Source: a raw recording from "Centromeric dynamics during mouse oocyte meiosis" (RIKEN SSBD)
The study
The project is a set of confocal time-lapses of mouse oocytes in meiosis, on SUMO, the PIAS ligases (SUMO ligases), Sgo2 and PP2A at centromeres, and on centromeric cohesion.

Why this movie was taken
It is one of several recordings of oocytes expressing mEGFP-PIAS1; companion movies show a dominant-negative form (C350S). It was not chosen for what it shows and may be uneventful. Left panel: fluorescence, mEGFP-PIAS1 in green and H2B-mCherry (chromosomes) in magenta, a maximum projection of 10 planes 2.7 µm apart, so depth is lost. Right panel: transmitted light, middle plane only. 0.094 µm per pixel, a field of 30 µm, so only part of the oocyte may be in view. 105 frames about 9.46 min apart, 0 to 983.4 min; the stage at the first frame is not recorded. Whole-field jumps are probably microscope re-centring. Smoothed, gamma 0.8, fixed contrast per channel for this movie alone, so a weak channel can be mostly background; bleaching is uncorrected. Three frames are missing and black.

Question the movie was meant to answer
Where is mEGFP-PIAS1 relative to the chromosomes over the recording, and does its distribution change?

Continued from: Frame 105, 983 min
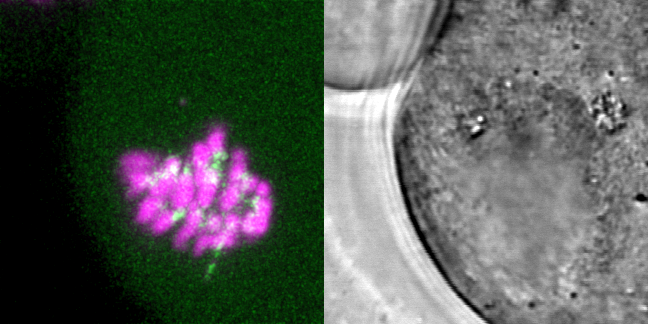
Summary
This mouse oocyte left prophase arrest, completed meiosis I and entered meiosis II. Its germinal vesicle broke down between 19 and 28 min, when the nucleolus disassembled and the chromatin condensed, as CDK1 activation would produce. For about seven hours, joined bivalents spread, regrouped and turned, repeatedly gaining and losing order along a common axis. This fits unstable attachments on an unlabelled, sometimes tilting spindle.

Anaphase I fell between 444 and 463 min, after which two chromosome groups lay at least 24 µm apart. Known biology attributes this to separase cutting arm cohesin while Sgo2-PP2A protects centromeric cohesin; none of these proteins was imaged. The retained chromosomes compacted by 501 min, then spread by 548 min without an interphase nucleus being seen. A membrane-bounded first polar body was clear by 586 min. The probable dyads then reshuffled until 983 min without a tight metaphase plate or anaphase II. One dyad strayed up to 14 µm from the set's centre at 842 to 870 min and probably rejoined. The cleft at 936 min closed again.

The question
The distribution changes in steps. At 0 min mEGFP-PIAS1 is nuclear and concentrated on chromatin. It falls more than tenfold between 9 and 19 min, before the nuclear outline disappears, so release through a leaky envelope is likelier than bleaching. A diffuse cytoplasmic signal then rises almost throughout. An even excess over the bivalents is measurable by 331 min and about 1.7 times the surroundings at 444 min, so association precedes anaphase I. Bright patches form at 520 min, peak at 530 to 539 min and fade to a low near 605 to 624 min. Compact foci build from about 738 min to the end, several at apparent sister junctions. This is probably pericentromeric chromatin, but no centromere marker confirms it.

Companion oocytes show that foci are not tied to meiosis II: two expressing PIAS1 had joined bivalents in all frames examined, without visible anaphase, yet gained foci late. A third divided and repeated the sequence of bright patches, fading and later foci. In one dividing and one non-dividing C350S oocyte no comparable foci were seen, which suggests a need for ligase activity, although contrast and expression differ. Each movie is one oocyte, with depth lost.

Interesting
1. An H2B-free PIAS1 body lies just outside the oocyte's edge at 482 to 511 min, and a companion oocyte shows one between oocyte and polar body. It is probably a midbody; PIAS1 may act on midzone proteins there. Confidence is moderate; tubulin labelling and SUMO staining would test it.

2. A PIAS1-positive strand, 2-4 µm long, projects from the dyads at 747 to 870 min, and another on a different side at 955 to 983 min. Companion oocytes with joined bivalents form similar strands, one several micrometres long, so they are a recurring structure. They could be stretched pericentromeric chromatin or microtubule bundles. Satellite-DNA and tubulin labels, or brief nocodazole, would distinguish these.

3. Polar-body chromosomes at 586 min have a faint, even PIAS1 excess but no patches, while the oocyte's dyads have them. Something retained by the oocyte may be needed. Confidence is low, because focus and PIAS1 amount differ.

4. The dyads formed no tight plate during roughly seven hours after polar body formation became clear, although in other mouse oocytes the meiosis II spindle becomes bipolar within minutes (PMC7253481). PIAS1 overexpression, imaging stress or tilt could explain this; confidence in a real defect is low. Uninjected and mEGFP-only oocytes, imaged in 3D with tubulin, would help.

